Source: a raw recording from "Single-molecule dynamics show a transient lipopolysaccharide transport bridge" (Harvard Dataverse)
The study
The authors image bacteria (inferred to be live Escherichia coli) with one dye-labelled Lpt subunit (LptA, B, C, D or E). From general knowledge, these proteins carry LPS from the inner to the outer membrane.

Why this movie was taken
It is one of many tracking recordings of LptA, the periplasmic subunit, with and without induction of LptC(G153R), a mutant with disrupted binding to LptA. This is the uninduced control (inferred: no arabinose mark in the file name). Yellow to white is labelled LptA (tag and dye unknown), by TIRF, which lights only the cell side next to the coverslip. Blue is cell bodies from one inverted phase-contrast still, taken about 20 s earlier and repeated in every frame: it cannot show change and may be offset. No stimulus is recorded. 150 frames, 0.10 s apart, 0 to 15.2 s, begin a 41 s recording; the spot-rich crop is 30.7 µm wide (0.080 µm per pixel). Smoothed, background-subtracted, fixed contrast, no bleach or drift correction. Spots can vanish by bleaching, blinking or leaving the lit zone; some may be dye on the glass. Brightness and counts are not comparable between movies.

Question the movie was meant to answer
How do labelled LptA molecules behave over time in cells when the LptC mutant is not induced?

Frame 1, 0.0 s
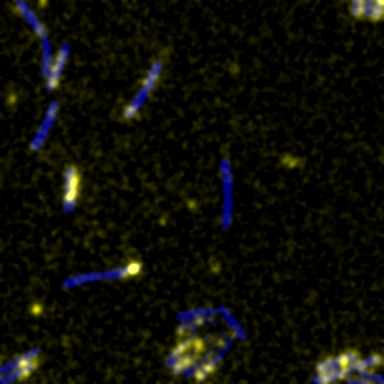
Gram-negative bacteria, here probably E. coli, build their outer membrane with LPS made at the inner membrane, so each LPS molecule must cross the watery periplasm. Other work shows that LptB2FG uses ATP to extract LPS and pass it to LptC, then along LptA, whose joined β-jellyroll domains form a bridge to LptD/E in the outer membrane. LptA held in a bridge should be nearly stationary or creep with its membrane partners, whereas free periplasmic LptA should move fast enough to blur within a 0.1 s frame. The recording probes that difference with the LptC(G153R) mutant uninduced, so the normal LptC–LptA contact should be largely available.

At the start, cells carry very unequal amounts of detectable LptA. One short cell is labelled along most of its length, a longer cell has one intense focus at a pole, clustered cells show many patches, and some isolated rods are almost unlabelled. This probably reflects uneven labelling or expression. The polar focus is too bright relative to other spots to assume one molecule; it could be many LptA copies, an aggregate or stuck dye. Spots away from cells are probably dye on the glass. One frame cannot separate bridged from free LptA; persistence and movement will.

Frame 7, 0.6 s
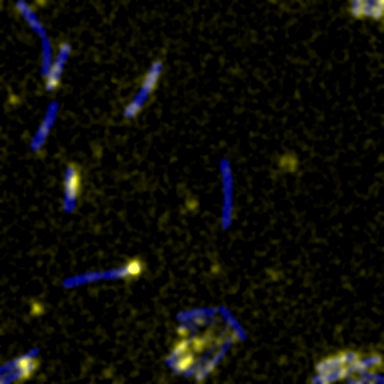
LptA shows two behaviours over this first 0.6 s: some is held in place while the rest changes from frame to frame. The polar focus stays at the cell end with little change in brightness. A freely diffusing periplasmic protein would probably spread about a micrometre in 0.1 s, so this LptA, if it is inside the cell, is immobilised. That fits bridges, but also an aggregate, and off-cell spots are just as still, so stillness alone does not prove a working bridge.

In the short, heavily labelled cell, signal fades over the interval, and one end loses most of its label by 0.6 s, leaving LptA concentrated toward the other half. No matching gain appears there, so bleaching or blinking, or LptA leaving the lit side, is more likely than movement along the cell. In the clustered cells, patches brighten, fade and rearrange, probably a mix of moving and flickering molecules too crowded to follow individually.

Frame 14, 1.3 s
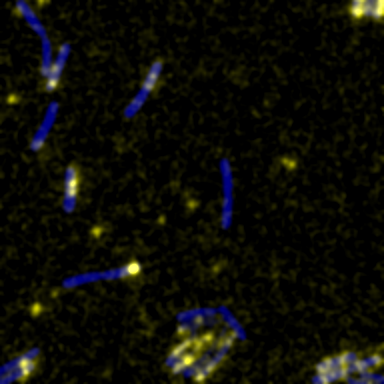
LptA still divides into a held population and a changing one, and single rods now show both more clearly than the crowded clusters. Where two rods meet, a modest LptA focus stays at the end of the shorter rod throughout this 0.7 s. It is far dimmer than the unchanged polar focus of the longer cell, so it could be only a few molecules, perhaps held in Lpt bridges.

In the isolated rod nearby, LptA stays in one half at two neighbouring sites about 0.8 µm apart, which keep their signal through nearly every frame. Only the label at the far end changes: it is lost by 0.7 s and returns briefly at 1.0–1.2 s. The near-half molecules therefore look held, while the far-end signal could be mobile LptA passing through or a separate molecule blinking; no continuous path links the two ends. The short, heavily labelled cell keeps its signal mainly in the same half, somewhat dimmer, without refilling the other half, so exchange along it is not evident.

Off-cell spots also persist, and one brightens in place, probably dye on the glass: neither stillness nor flicker alone identifies LptA's binding state.

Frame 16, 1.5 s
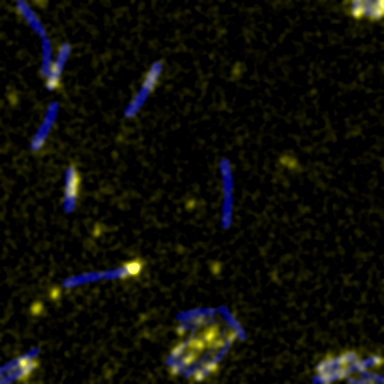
LptA keeps its overall arrangement over these 0.2 s; the clearest redistribution is among the clustered cells. There, a strong patch of LptA fades on one side while patches nearer the middle brighten within two frames. Freely diffusing periplasmic LptA could cross that distance in this time, but unrelated molecules blinking on and off in packed cells would look the same, and no patch can be followed between the two places.

In the isolated rod, LptA signal stays at the same two sites in one half through all three frames, with nothing clear at the far end, which supports the reading that some LptA is held there. The polar focus and the short cell's labelled half also stay in place.

A spot about 1 µm beyond the long cell's other end brightens within 0.1 s and holds, while two other off-cell spots dim. Dye on the glass probably switches this fast, so sudden gains inside cells need not mean LptA arriving.

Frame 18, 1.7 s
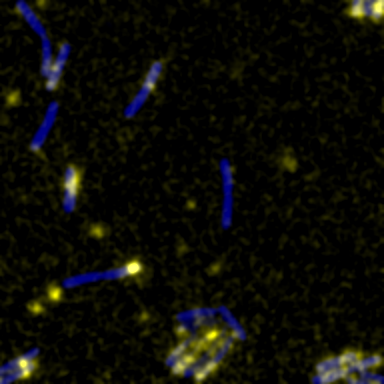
LptA stays in much the same places over these 0.2 s, and the main change is in one of the weaker held populations. Where the two rods meet, the LptA focus at the shorter rod's end dims between 1.5 and 1.6 s to about half and stays weaker at 1.7 s, with some signal left at the same place. If this focus is only a few molecules, as guessed earlier, one losing its fluorescence would look like this; release of LptA from a bridge into the periplasm is also possible. No new focus in that rod shows where released LptA went. A weak signal does appear at 1.7 s near the tip of the neighbouring longer rod, but LptA released into one cell's periplasm could not cross to another. An off-cell spot nearly disappears and returns in place over the same frames, so dimming alone does not show unbinding.

In the clustered cells, one patch near the middle persists through all three frames while a neighbouring one weakens, suggesting some LptA is held there too. The isolated rod keeps its signal in the same half, adding slightly to the case for confinement. The polar focus remains fixed.

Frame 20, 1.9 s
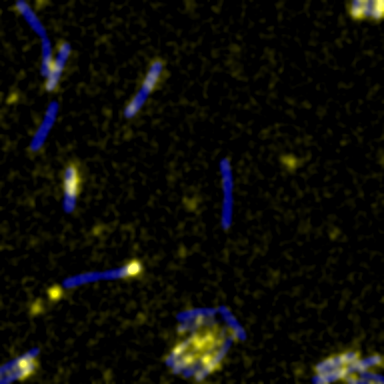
LptA now appears to move along a cell, in the longer rod of the touching pair. The focus that appeared near that rod's tip at 1.7 s brightens and by 1.9 s lies about 0.4 µm further from the tip. A shift that can be followed frame by frame is much slower than free periplasmic diffusion, so this LptA may be tethered to a mobile membrane partner. The shorter rod's own LptA stays put beside it, as a weakened end focus and a second focus about 1.1 µm in, where the rods cross.

In the isolated rod, LptA stays in its usual half at 1.7 and 1.8 s, then at 1.9 s a patch appears at the opposite end. The usual half loses no clear signal, so this is probably a different molecule, un-blinking or arriving from the unlit side, and the held LptA need not have moved.

In the clustered cells, the strong patch near the middle breaks into a diffuse streak by 1.8 s and several patches by 1.9 s. My earlier suggestion that LptA is held there is therefore doubtful; mobile LptA in overlapping cells, or blinking, explains it as well.

The long cell's polar focus stays bright and fixed, but so does the off-cell spot beyond that cell's other end, so its immobility still does not indicate a bridge.

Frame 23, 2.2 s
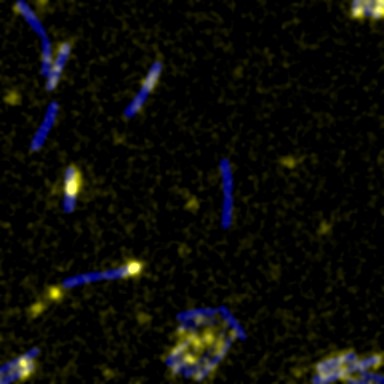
LptA in the short, heavily labelled cell becomes more compact: its signal is drawn out along one half at 1.9 s, then from 2.0 s a brighter focus sits near mid-cell and stays through 2.2 s, with weaker label still reaching toward the same end. The cell's total signal rises slightly, so some LptA has lit up or arrived from the unlit side rather than only gathering. Some may have been captured, perhaps in bridges, because free LptA should not hold a focus for three frames. Dye recovering on LptA already held there would look the same.

In the isolated rod, the far-end signal of 1.9 s weakens, while LptA persists at its two sites in the usual half. That fits held molecules better than free exchange along the cell.

In the longer rod of the touching pair, the moving LptA keeps going away from the tip and by 2.2 s is about 0.7 µm from where it appeared. The shorter rod keeps its weakened end focus and the focus at the crossing, so some LptA is still held in that cell while LptA in its neighbour moves. Patches in the central cluster dim, probably through blinking, bleaching or movement. The polar focus stays fixed.

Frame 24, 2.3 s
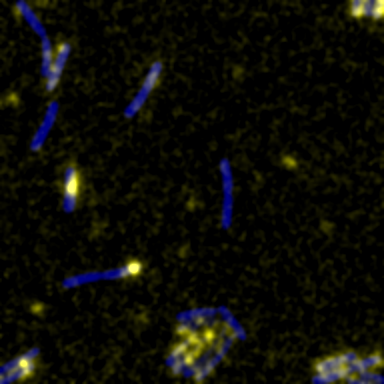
The clearest change is outside the bacteria: the spot about 1 µm beyond the long cell's unlabelled end disappears between 2.2 and 2.3 s, after switching on near 1.4 s and brightening over the next half second. Loss in one frame suggests a single dye, or very few, bleaching, blinking off or leaving the glass. A dimmer neighbouring spot remains, so focus drift is unlikely. The spot's roughly 0.9 s lifetime shows how short some tracks can be for reasons unrelated to LptA binding.

LptA at the opposite pole of that cell stays bright and fixed, which fits several dyes at one site, though not that it is a set of bridges; the focus is too bright for the display to show small losses.

In the short cell, the mid-cell LptA focus lasts a fourth frame, modestly supporting capture there. In the isolated rod, LptA persists at its usual sites while the last weak signal in the far half fades, with no matching gain, so bleaching or blinking explains this as well as movement. In the longer rod of the touching pair, the moving LptA advances again, now about 1 µm from where it appeared.

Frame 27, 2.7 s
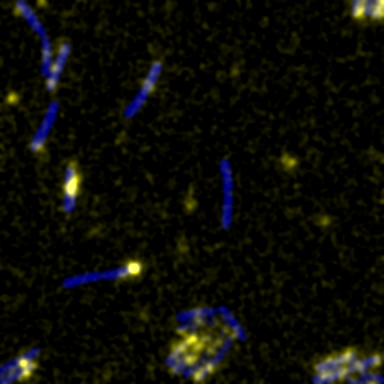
LptA in the short cell remains captured near mid-cell: its focus, compact since 2.0 s, has now held for about 0.7 s, while weaker label still reaches one end. Lasting this long without spreading makes immobilised LptA likelier, whether in bridges or aggregated, and a chance meeting of mobile molecules less so.

The longer rod of the touching pair shows the opposite behaviour. Its LptA focus has travelled about 1.2 µm along the cell in 1 s. Free periplasmic LptA would blur across such a distance in a frame or two. Membrane proteins in E. coli spread at about 0.01–0.1 µm²/s over such distances (PMC3485324), so this LptA is slow enough to be carried by a membrane partner such as LptC, though brisk for one.

In the isolated rod, one of the two held sites goes dark between 2.5 and 2.7 s while the other, nearer mid-cell, stays, as if one molecule bleached, blinked off or was released. In the clustered cells, a strong patch weakens from 2.4 s, and by 2.7 s another about 1 µm away is brightest; movement or separate molecules blinking would both fit. A nearly unlabelled rod shows weak signal at one pole at 2.7 s, too brief to interpret.

The off-cell spot whose survival I used against focus drift is also gone by 2.4 s; the steady polar focus and other glass spots are better evidence against drift.

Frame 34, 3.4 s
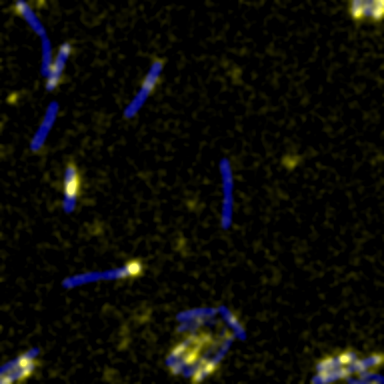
LptA now shows what may be a brief capture in a sparsely labelled cell. The weak polar signal in the rod next to the touching pair, which I called too brief to interpret, stays at that pole through 3.1 s and is gone by 3.2 s. A dwell of about 0.4 s outlasts free diffusion, so one or a few LptA molecules may have been held there, perhaps in a bridge. Its loss could be release, but bleaching is equally likely, and no signal reappears along the rod.

In the isolated rod, LptA stays at its remaining site just off mid-cell throughout, a further sign that it is held there rather than mixing along the cell. In the longer rod of the touching pair, the moving LptA is lost after 2.7 s, through bleaching, blinking or leaving the lit side. The short cell's focus has now held for about 1.4 s, and the polar focus is unchanged.

By contrast, another nearly unlabelled rod shows polar signal only at 3.3 s, and an off-cell spot appears only at 2.9 s; such one-frame flashes cannot distinguish mobile LptA from dye blinking.

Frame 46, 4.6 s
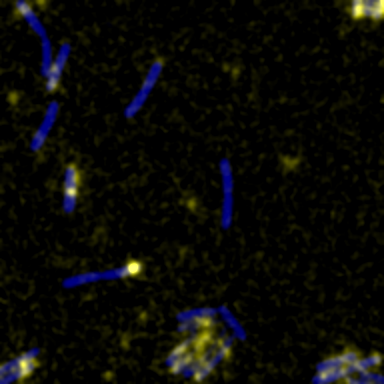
Much of the visible LptA is lost over these 1.2 s, including some that I read as held. In the short cell, the strong focus dims from about 3.6 s and signal is drawn out along one half, briefly as two patches, before a smaller focus remains near mid-cell at 4.6 s. The earlier "single focus" was therefore probably several LptA molecules close together, some bleaching or released while others stayed. Nothing fills the cell's opposite half, so bleaching is the simpler explanation.

In the isolated rod, the last held site, just off mid-cell since the start, goes dark within two frames at 3.6–3.8 s. So abrupt an end after more than 3 s in place suggests one or very few LptA molecules bleaching or being released, and only faint, scattered signal follows.

In the clustered cells, one patch near the outer edge stays put and bright from 3.4 to 4.1 s, then fades away by 4.6 s, the clearest sign there of held LptA. By 4.6 s the remaining signal is more diffuse, which suits mobile LptA or many dim, overlapping molecules.

At the far end of the touching pair's longer rod, LptA stays near the cell tip until about 4.5 s and begins to move inward by 4.6 s. The unchanged polar focus in the long cell argues against defocus causing these losses.

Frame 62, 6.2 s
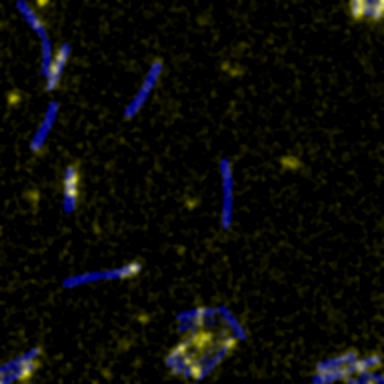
LptA at the long cell's pole abruptly loses much of its signal between 4.7 and 4.8 s, after staying bright since the start; a weaker focus then remains at the same pole through 6.2 s. A drop this sudden suggests a few bright emitters rather than many independent dyes, which should bleach gradually, or part of a cluster detaching or leaving the lit zone. No comparable focus appears along the cell, and off-cell spots persist, which argues against LptA release into that periplasm and against defocus.

In the touching pair's longer rod, LptA moves inward from the cell tip, covering about 0.8 µm between 4.6 and 5.5 s; after a half-second gap, a focus about 0.5 µm further along continues the same way by 6.0–6.2 s. This second slow passage strengthens the idea of LptA carried by a membrane partner, although the gap could hide a change of molecule.

In the shorter rod, LptA at the end focus doubles in one frame at 4.8 s and returns to its earlier level by about 6.1 s. That fits one extra molecule captured for about a second, perhaps in a bridge, or a resident molecule un-blinking. The focus at the crossing persists beneath, and from 6.1 s weaker label appears further along this rod.

The short cell's label still favours one half, without refilling the other.

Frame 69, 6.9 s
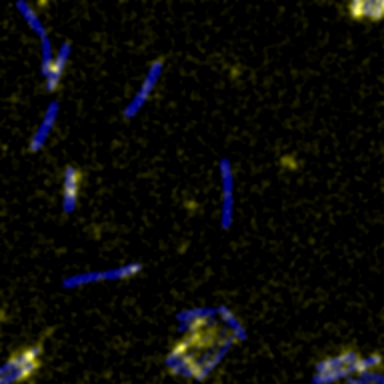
LptA at the long cell's pole drops in a second step: the remaining focus is still bright at 6.3 s, dims within one frame at 6.4 s, and leaves weak label near that pole through 6.9 s. Two abrupt losses support a few bright emitters over many independent dyes. Bleaching is the simplest cause, since no focus appears elsewhere along the cell, but part of an aggregate leaving the lit zone remains possible.

In the touching pair's shorter rod, the label spread along the cell at 6.2 and 6.3 s is gone by 6.5 s, leaving the two foci that were there before it: one at the rod's end and one where the rods cross. The crossing focus is no brighter at 6.5 s than earlier, so the spread LptA was not visibly captured there; it more likely blinked, bleached or left the lit side. That focus strengthens by 6.8–6.9 s, though label also appears at the longer rod's tip beside it and the rods touch too closely to divide the gain. In the longer rod, the LptA moving inward reaches about 0.5 µm further by 6.7 s before fading.

The short cell's label thins further without filling its other half, again favouring bleaching over exchange.

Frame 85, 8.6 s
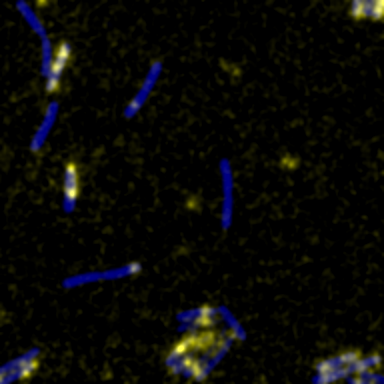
LptA becomes detectable again in two cells, which bleaching alone cannot explain. In the shorter rod of the touching pair, the focus at the crossing brightens over 6.9–7.3 s and stays bright to 8.5 s; label lights up in the far half from about 7.1 s, and the end focus strengthens for about half a second near 8.0 s, until label covers most of the rod by 8.6 s. The pattern now follows that rod's axis, so most of this LptA probably belongs to it. Its overall gain suggests dyes recovering or LptA entering the lit side, rather than one captured molecule moving along the cell.

In the short cell, LptA brightens from 8.1 s near mid-cell and toward the labelled end. This corrects my emphasis on bleaching: some earlier losses there were probably reversible. The other half still stays dark, so free mixing along the cell remains unseen.

In the isolated rod, a weak LptA focus just past mid-cell holds from before 6.9 s to 8.2 s, then vanishes as another appears about 1.1 µm toward one end and stays through 8.6 s. One molecule released and recaptured would look like this, and so would two held molecules whose dyes switch at nearly the same time. The long cell's dim polar focus persists, so some LptA there is still held.

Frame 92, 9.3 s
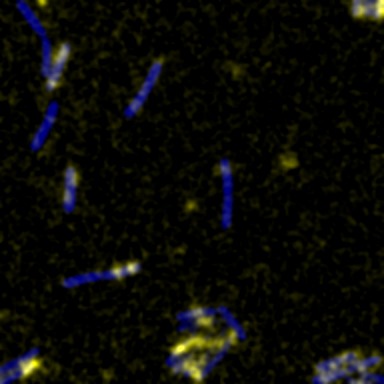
LptA becomes visible at a new place in the long cell: a bright focus appears within one frame at 9.0 s, about 1.4 µm in from the labelled pole. It stays at nearly the same spot through 9.3 s, while signal between it and the pole strengthens. The polar focus is still present when the new one appears, so the LptA there did not simply relocate. Free LptA should not hold position this long, so some may have been captured, perhaps in a bridge, after arriving from the unlit side; a dye recovering on already-held LptA fits equally well. That recovery is possible makes my bleaching explanation for the earlier polar losses less secure.

In the touching pair's shorter rod, the bright LptA focus at the crossing collapses between 8.6 and 8.7 s, while the end focus and the far half stay labelled. A one-frame loss of this kind suggests dyes switching off together, or release of a small group.

In the short cell, LptA dims after 8.8 s, and from 9.2 s a weak focus sits just inside the half I described as staying dark, so limited exchange along the cell is now possible. In the isolated rod, the focus near one end stays in place throughout, and a second one shows near mid-cell only at 8.7–8.9 s; a brief capture or a blinking dye would both fit.

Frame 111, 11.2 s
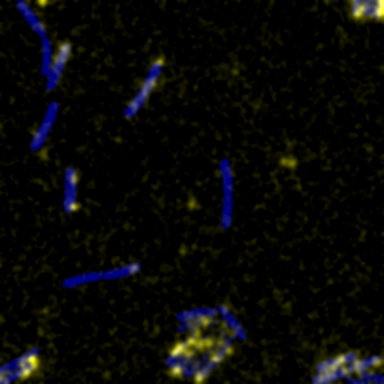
LptA lets go of, or goes dark at, the inner site in the long cell. The focus first seen at 9.0 s is still in place at 10.2 s and has all but gone by 10.3 s, while the dimmer polar focus remains. Until 9.6 s label also lies between them, but the pole gains nothing lasting when the inner focus disappears. A dwell of about 1.3 s supports LptA being held there, perhaps in a bridge or aggregate; its end could be release or bleaching.

In the short cell, a focus lights up close to the opposite end in one frame at 9.7 s, just as the weak focus about 0.6 µm further in is lost, and it then holds its place through 11.2 s. My picture of a permanently dark half was wrong: labelled LptA can occupy both halves. The paired gain and loss could be one molecule hopping and being recaptured, although blinking of two resident molecules would look similar.

The touching pair's shorter rod loses its end focus within two or three frames by 10.1 s. LptA had been visible at that place since the start, so this site held some LptA for about 10 s; the rod keeps label at its other end. The isolated rod keeps the focus that appeared at 8.2 s and gains a brighter one at its opposite end from about 10.3 s, alongside changing label between them, so held and mobile LptA may coexist there.

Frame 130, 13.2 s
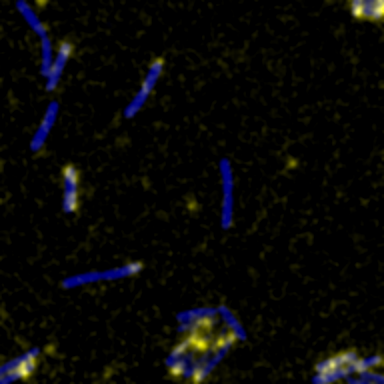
LptA becomes visible again away from the pole of the long cell. Its polar focus flashes brighter in a single frame at 11.5 s, then a second focus appears about 1 µm inward at 12.0 s, stays in place to about 12.6 s and is gone by 12.8 s, while dimmer polar label remains. This focus lies 0.4–0.6 µm nearer the pole than the one held from 9.0 s, several times the scatter of the fitted positions, so it is probably a separate holding site, or LptA that moved between the two episodes, rather than the same resident molecules blinking. No path links it to the pole. The polar flash shows that earlier losses there need not have been permanent bleaching.

In the short cell, LptA near the newly labelled end stays in place throughout, now about 3.5 s in all, and by 13.2 s both ends are bright, supporting LptA held in both halves. In the isolated rod, the focus held since 8.2 s gives way at about 11.8–12.0 s to bright label slightly nearer mid-cell, then to weaker label at mid-cell, over about half a second, while the opposite end focus persists. The order suits a held LptA coming free and moving slowly inward, though separate molecules blinking remain possible.

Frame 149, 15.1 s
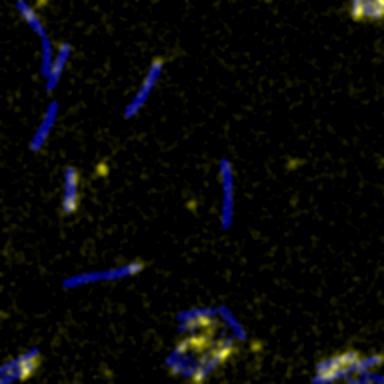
LptA in the short cell remains held at the site near its newly labelled end, which keeps its signal in every frame and has now lasted about 5 s, while brighter signal comes and goes around it. Label also appears toward mid-cell near 14.0 s. A bright focus then sits in the opposite half from 14.2 to 14.6 s; as it fades, the end site brightens sharply at 14.7–14.8 s, about 2 µm away, and falls back by 14.9 s. Free periplasmic LptA could cross in that time and be briefly recaptured, but separate molecules blinking at each end would look the same. Stable and short-lived holding thus seem to coexist in this cell.

The long cell's polar LptA stays put while its brightness rises and falls, with no inner focus returning: the molecules are probably still held there while their dyes flicker. The isolated rod also keeps end label throughout. In the touching pair, the shorter rod's end focus gives way to weak label along the rod, consistent with release or bleaching. In the sparsely labelled rod beside the pair, faint LptA shifts about 1 µm along the cell between 13.4 and 13.8 s.

Two off-cell spots switch on and persist, so even now stillness cannot prove bridging. With the mutant uninduced, LptA thus appears both held and mobile, in proportions this movie cannot measure.

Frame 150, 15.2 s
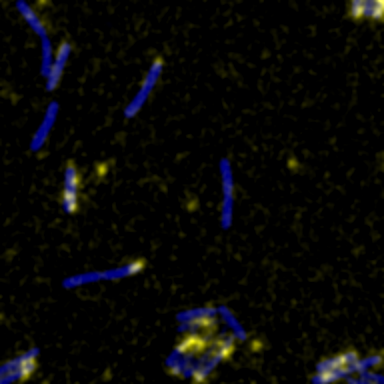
LptA keeps the same arrangement over this last 0.1 s, and the changes are no larger than the flicker seen between earlier frames. The long cell's polar focus brightens again in place, with no loss elsewhere along that cell that could have supplied it. This adds to the view that LptA stays held at this pole while its dyes fluctuate, although small movements in and out of the lit zone could also vary the signal. The short cell carries label in both halves, strongest in two patches toward one end, and the isolated rod keeps its end focus.

My last conclusion that LptA appears both held and mobile needs sorting by strength. Persistent foci support holding, whether in bridges, aggregates or by other means. Slow movement is best supported in the longer rod of the touching pair, where LptA could be followed from frame to frame along the cell; elsewhere mobility is inferred from reshuffling that blinking could also produce. Fast, free periplasmic LptA was never resolved and would be hard to see at this exposure. Many linked single-molecule tracks, and comparison with cells in which LptC(G153R) is induced, would be needed to tell whether the held LptA depends on LptC.

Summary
In E. coli, other work shows that LptB2FG uses ATP to extract LPS from the inner membrane and pass it through LptC and a periplasmic LptA bridge to LptD/E in the outer membrane. Bridged LptA should stay nearly still or creep with its membrane partners; free LptA should blur within one 0.1 s frame.

Here, labelled LptA was unevenly distributed among cells from 0.0 s. The long cell kept an LptA focus at one pole; its brightness fell in single steps at 4.7–4.8 s and 6.4 s, and later fluctuated in place. Inner foci appeared at 9.0–10.2 s and, 0.4–0.6 µm nearer the pole, at about 12.0–12.7 s. The short cell held LptA near mid-cell from 2.0 s, dimmed from about 3.6 s, and from 9.7 s kept a focus near its other end until the movie ended. The isolated rod kept LptA at two fixed sites until about 2.6 and 3.7 s, and at others later. In the touching pair, the shorter rod's end held LptA until about 10 s, while LptA in the longer rod moved slowly along the cell at 1.7–2.7 s and from about 4.6 s. Blinking, bleaching and movement probably all contribute.

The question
The movie answers this partly. With the LptC mutant uninduced, much of the visible LptA in sparsely labelled cells stays at fixed places for tenths of a second to about 10 s, and the polar population is visible at 0.0, 3.4, 9.3 and 15.2 s. These sites often gain or lose signal in one or two frames, as expected of one or a few molecules. A second behaviour is slow movement: LptA in the longer rod travels about 1.2 µm in 1 s, too slowly for free periplasmic protein and brisk for a membrane protein (0.01–0.1 µm²/s, PMC3485324), so it may be tethered to a membrane partner. Other reshuffling could be capture and release or blinking of separate molecules. Fast free LptA is not resolved. Neither binding fractions nor dependence on LptC can be judged, because foci may be bridges or aggregates, glass spots are equally still, and this movie has no induced cells.

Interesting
1. LptA moves steadily along the longer rod of the touching pair, about 1.2 µm from 1.7 to 2.7 s and about 2 µm, with a gap, from 4.6 to 6.7 s. The movement is clear; its carrier is not. LptA bound to LptC in the inner membrane but not yet bridged is one guess; chance runs of diffusion are another. Simultaneous tracking of LptA with LptC or LptD in a second dye would test this.

2. The polar LptA of the long cell dims in sudden steps and later brightens again without leaving the pole. A small group with few active dyes, aggregated or bridged, is possible. Step counting, a fixed-cell control and a different dye would separate dye behaviour from LptA turnover.

3. The long cell is narrowed at its middle in the phase still, as if dividing, and all its clear LptA foci stay in one half. A constricted periplasm slowing exchange is one guess, but bound molecules or chance labelling explain it as well. Confidence is low. Photobleaching one half of a free periplasmic fluorescent protein, with membrane staining for a septum, would test this. The short cell, whose label favoured one half until about 9 s, shows no such narrowing.

